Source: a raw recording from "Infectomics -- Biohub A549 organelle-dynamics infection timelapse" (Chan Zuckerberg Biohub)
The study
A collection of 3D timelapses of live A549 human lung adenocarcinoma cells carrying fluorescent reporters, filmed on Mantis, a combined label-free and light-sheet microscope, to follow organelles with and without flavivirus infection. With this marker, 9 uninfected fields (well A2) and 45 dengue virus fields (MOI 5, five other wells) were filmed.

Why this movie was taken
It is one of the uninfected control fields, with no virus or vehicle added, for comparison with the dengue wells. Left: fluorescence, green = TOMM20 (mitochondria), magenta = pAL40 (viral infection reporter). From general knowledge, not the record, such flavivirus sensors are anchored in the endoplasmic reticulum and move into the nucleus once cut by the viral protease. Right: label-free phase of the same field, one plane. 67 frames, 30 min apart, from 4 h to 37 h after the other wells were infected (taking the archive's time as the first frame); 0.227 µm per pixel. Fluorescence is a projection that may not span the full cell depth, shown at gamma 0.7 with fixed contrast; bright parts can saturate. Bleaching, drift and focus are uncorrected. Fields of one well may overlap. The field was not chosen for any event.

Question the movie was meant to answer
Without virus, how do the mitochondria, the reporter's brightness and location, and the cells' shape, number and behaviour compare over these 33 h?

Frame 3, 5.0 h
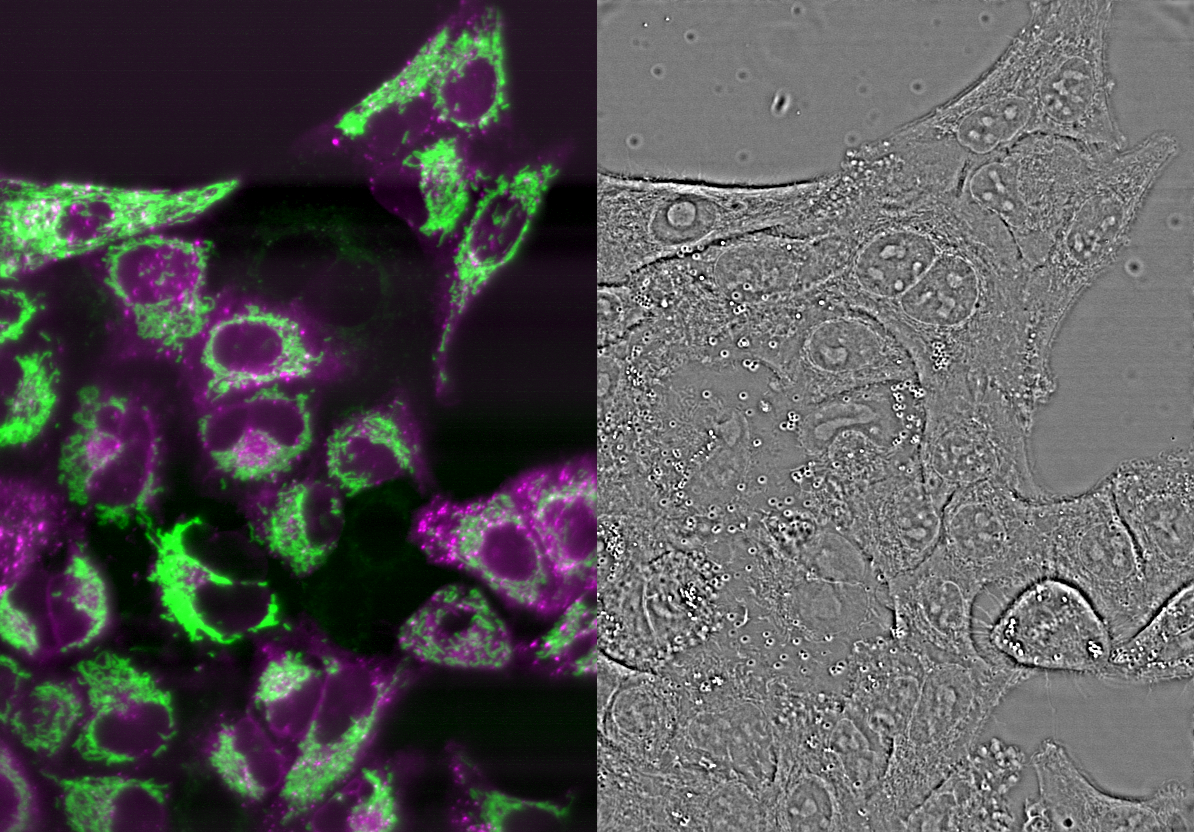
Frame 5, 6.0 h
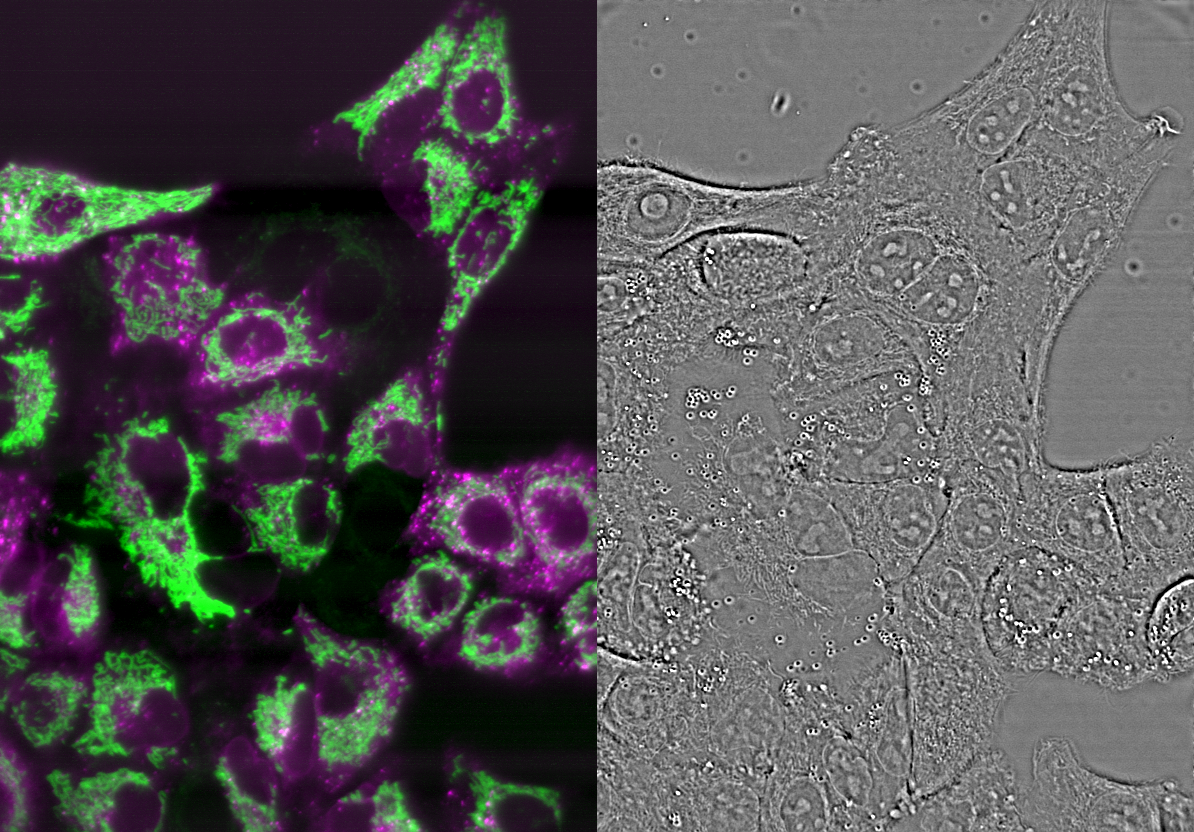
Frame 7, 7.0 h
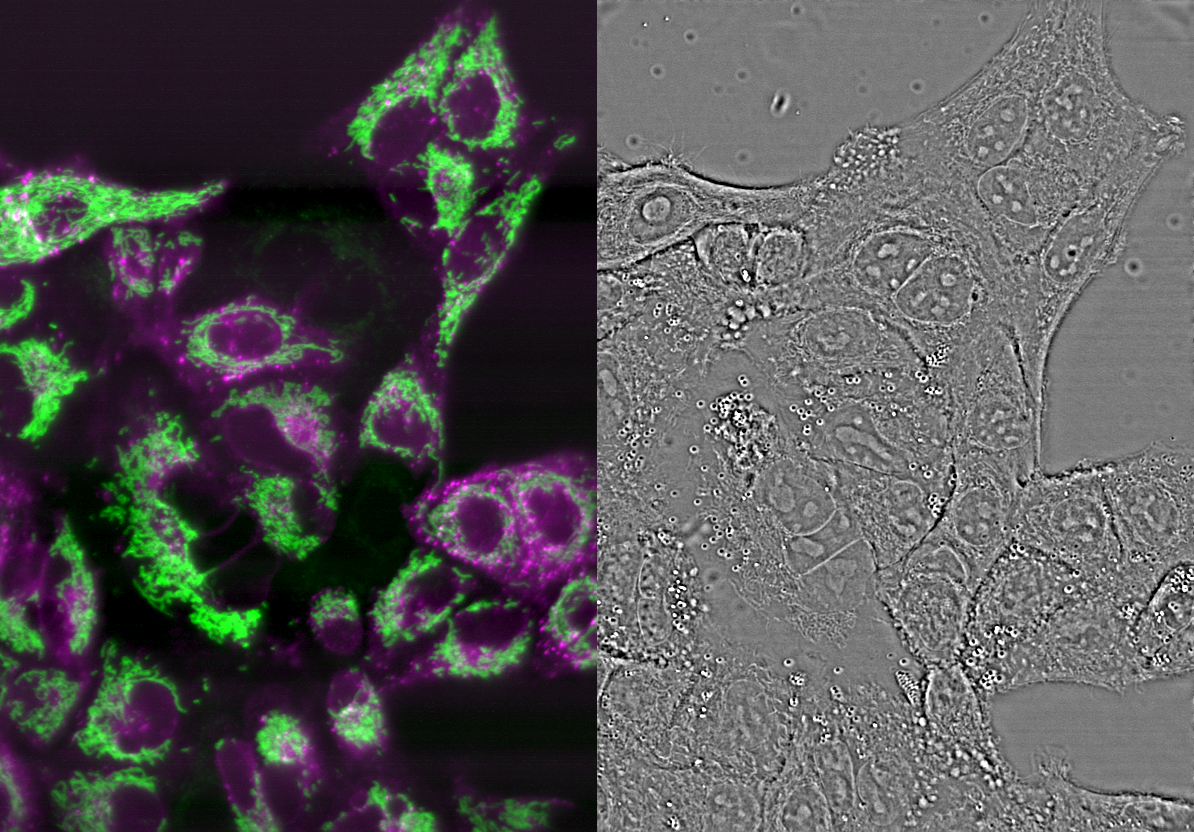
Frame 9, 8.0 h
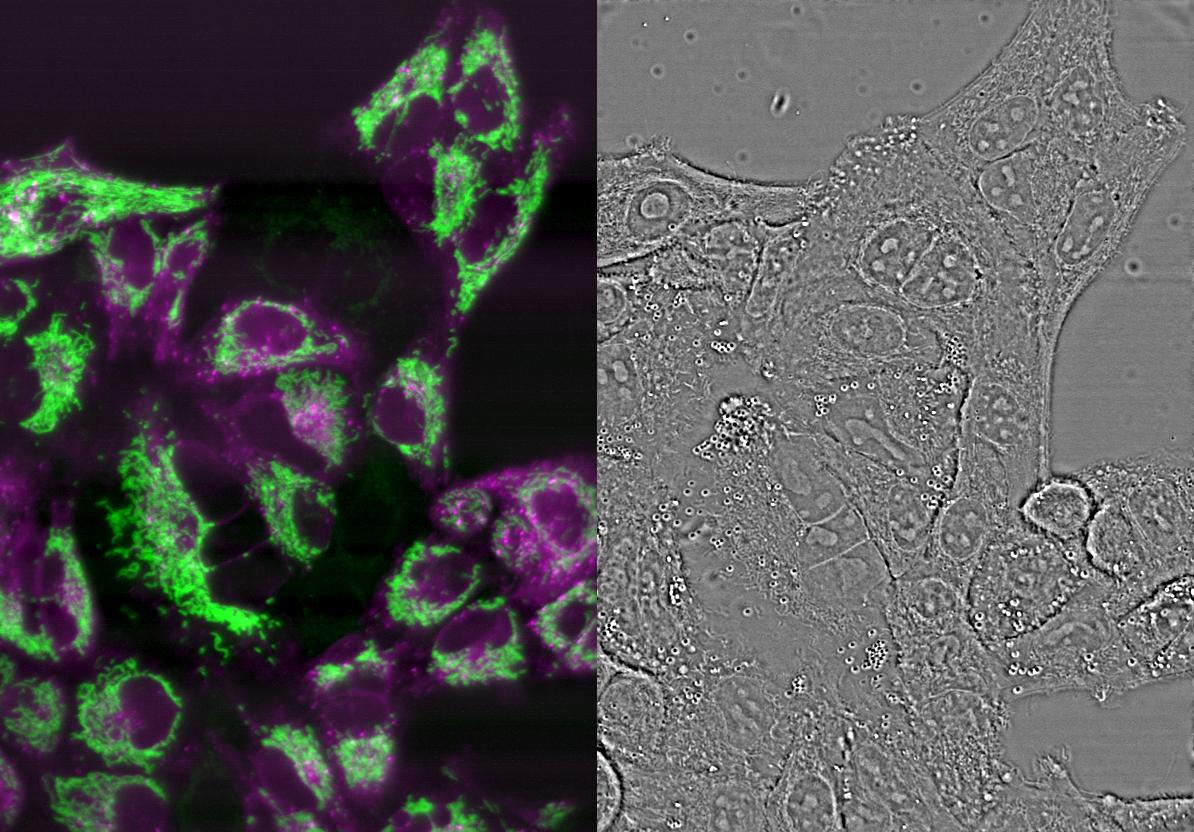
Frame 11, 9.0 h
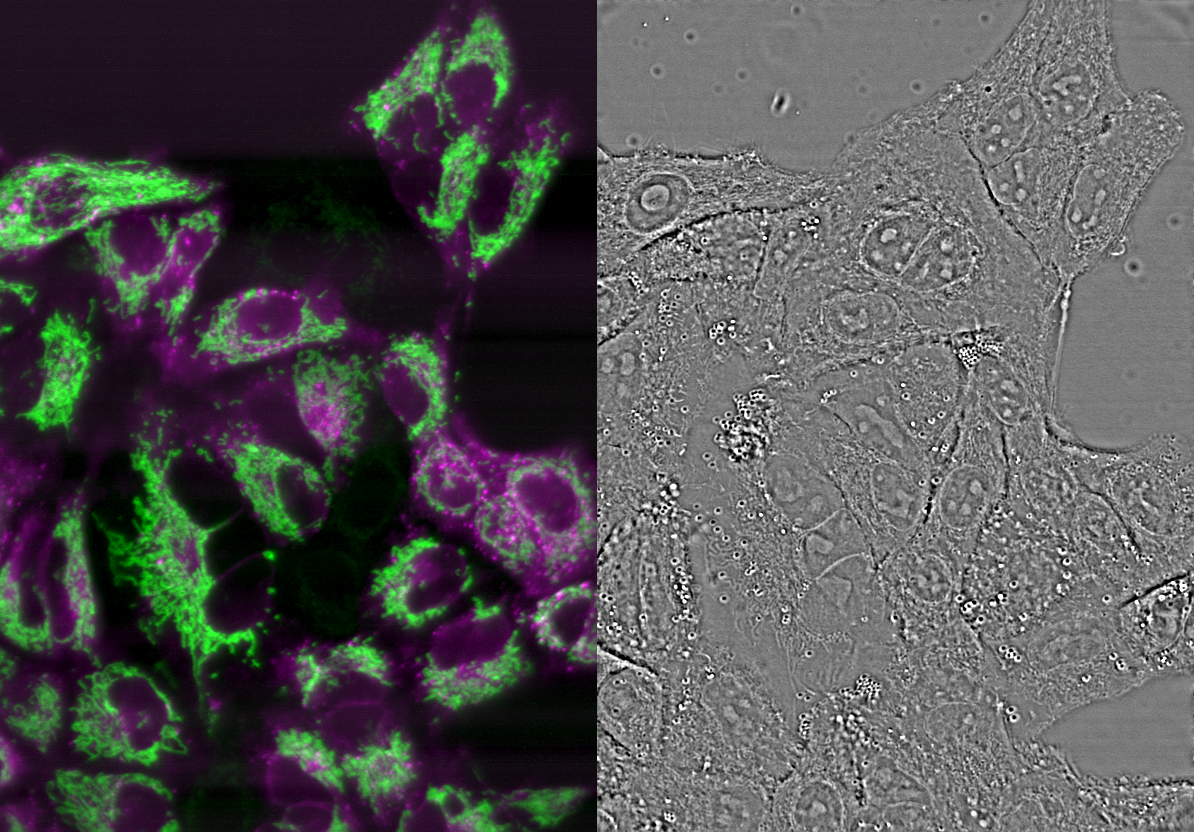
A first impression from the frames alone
Apparent spontaneous fusion of two uninfected cells makes a trinucleate cell whose mitochondria mix over about 7 h. Seen: two separate cells at 4-4.5 h are bridged by mitochondria at 5 h. By 6 h bright mitochondria flank the neighbour's nucleus, its reporter mass scatters, and three nuclei then share one mitochondrial mass for 30 h. The TOMM20 difference between the two ends is gone by 12.5 h. Inference: the cytoplasms joined, and mitochondrial fusion, division and transport evened out the marker. Spontaneous fusion of epithelial cancer cells is known but seldom caught with a built-in label difference. As a control it also shows that multinucleate cells need not be caused by virus. The cause is unknown; the pair could also be earlier sisters reopening a persistent bridge.

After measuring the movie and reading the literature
Two uninfected lung cancer cells appear to merge
In one virus-free control film, a cell with two nuclei and its one-nucleus neighbour appear to join into a single three-nucleus cell, and their differently bright mitochondria even out over roughly five to seven hours.

Two tests that would settle this could not be run: there is no membrane marker or 3D stack here, and nothing was filmed before 4 h. The claim is therefore one probable fusion (1 pair in the main movie, none in the 5 others), not a demonstrated one.

At 4-4.5 h two uninfected A549 cells differ in two markers. B has two nuclei and bright TOMM20; A has one nucleus, dimmer mitochondria and two to three times the reporter. A gap dark in both channels separates them. At 5 h A's dim mitochondria reach B's edge, which is contact only. By 5.5 h bright tubules lie beside A's nucleus, and by 6 h they flank it. The nuclei close from 31-35 to 12 µm by 7 h; phase shows three abutting. They share one mitochondrial mass to the end, 30 h later. The bright-to-dim ratio along the cell falls from above 2 to about 1.15 by 9-10.5 h and 1.0 at 12.5 h.

Some measurements are not clean. A's reporter already fell 24% before visible exchange, against 13% in an unfused neighbour, and rises again at 7 h. Summed reporter of the joined cell is 66-77% of the pair's, summed TOMM20 108-117%. The TOMM20 ratio fluctuates and later drops below 1, and one nucleus keeps less reporter signal than the other two. Hand-drawn regions and out-of-focus light may account for these, so they are not used as proof.

Could the images mislead? The projection could stack two overlapping cells, but the nuclei abut in the single phase plane and the contrast disappears. It cannot tell fused mitochondria from intermingled ones, so mitochondrial fusion stays untested. Saturation hides part of the initial contrast; uniform bleaching leaves a ratio unchanged. The 30 min interval hides the moment of joining.

The serious rival is a reopened bridge between sisters. One apparent case occurs in the same movie, some 2.5 h after division. Those daughters are alike; A and B are not, and B already has two nuclei. I put fusion at 85% and this rival at 11%.

No second case of unlike cells merging was seen in 4 other controls or 1 dengue field, by eye on sampled frames; no rate can be given.

The record reports nothing. The nearest opened paper shows spontaneous A549 fusion with stem cells (PMC3916343); re-mixing over hours is known in induced polykaryons (PMC2912852). What is left is one well-timed homotypic example, and a reminder that a multinucleate cell in this assay need not be viral. The cause is untested; a refractile body near the junction is only a lead.

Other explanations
1) Earlier sisters reopening a bridge closed to both markers (about 11%). An apparent case, n = 1, is in the same movie: a cell divides at f18-19, daughters are apart in TOMM20 at f20-23, then two nuclei share a mitochondrial mass from about f24-29. Against for A/B: B already has two nuclei, markers differ 1.7-2.5-fold (TOMM20) and 2.2-2.9-fold (reporter), nuclei start 31-35 µm apart. Not excluded, since nothing was filmed before 4 h.
2) Overlap in projection (about 2%). Against: nuclei abut in the phase plane, one mitochondrial mass for 30 h, contrast erased.
3) Transfer of mitochondria without fusion (about 1%). Against: the nuclei gather and stay together to f67.
4) Entosis (about 1%): no vacuole ring or degradation seen by eye; not measured.
5) Bleaching, saturation: uniform bleaching cannot change a within-cell ratio; saturation makes early contrast too small. Neither explains the nuclear gathering.

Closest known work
Nearest, PMC3916343 (opened at passages): spontaneous A549 x mesenchymal stem cell hybrids, 2.91% of cells after 72 h, two-colour, images at 2 h intervals for another lung line. Same: A549 fuses spontaneously. Left as new: a homotypic A549 example, timed to about half an hour, with organelle label mixing followed; a small addition, n = 1.
PMC10071245 (opened at passages): review; cancer cells may fuse homotypically, rarely; cites spontaneous tumour-cell fusions and apoptosis-enhanced fusion. Same class of event; no live organelle record in the passages read.
PMC2912852 (opened at passages): induced fusion, respiratory complexes fully re-mix in 10-24 h; matrix and outer-membrane proteins said to mix homogeneously. Same: mixing in polykaryons over hours. Differs: induced, fixed time points, inner membrane.
PMC2669054 (opened at passages): live video of myxofibrosarcoma; almost all multinucleate cells came from failed cytokinesis, only one seemed fused. This favours caution over fusion as a default.
PMC6199859 (opened at passages): polynucleate A549 after staurosporine, a significant fraction in treated but not untreated cultures. No fusion reported in the passages read.
PMC13761059, PMC6558479, PMC8198754 (not opened, abstracts only): cancer-cell fusion with overexpressed syncytin-1, with cobalt chloride, or with stem cells.

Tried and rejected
Bright cell in control 002000 as a second fusion: mitosis at f5, two nuclei by f7-11, so binucleation after division. Upper-middle pair in the main movie: apparent re-merging of sisters. Component tracking changes area abruptly at f15 and f23 (and is small at f28); those values carry no weight. The nuclear-patch value for B2 at f1 (0.115) is contaminated by the bright juxtanuclear mass and was dropped. Mass balance as proof of fusion: withdrawn, since the reporter falls by 23-34% and TOMM20 rises by 8-17%. Not run: membrane continuity, 3D, organelle-level mixing, blinded fusion count. Searches found no live record of homotypic A549 fusion with mitochondrial mixing, but cover titles and abstracts only.

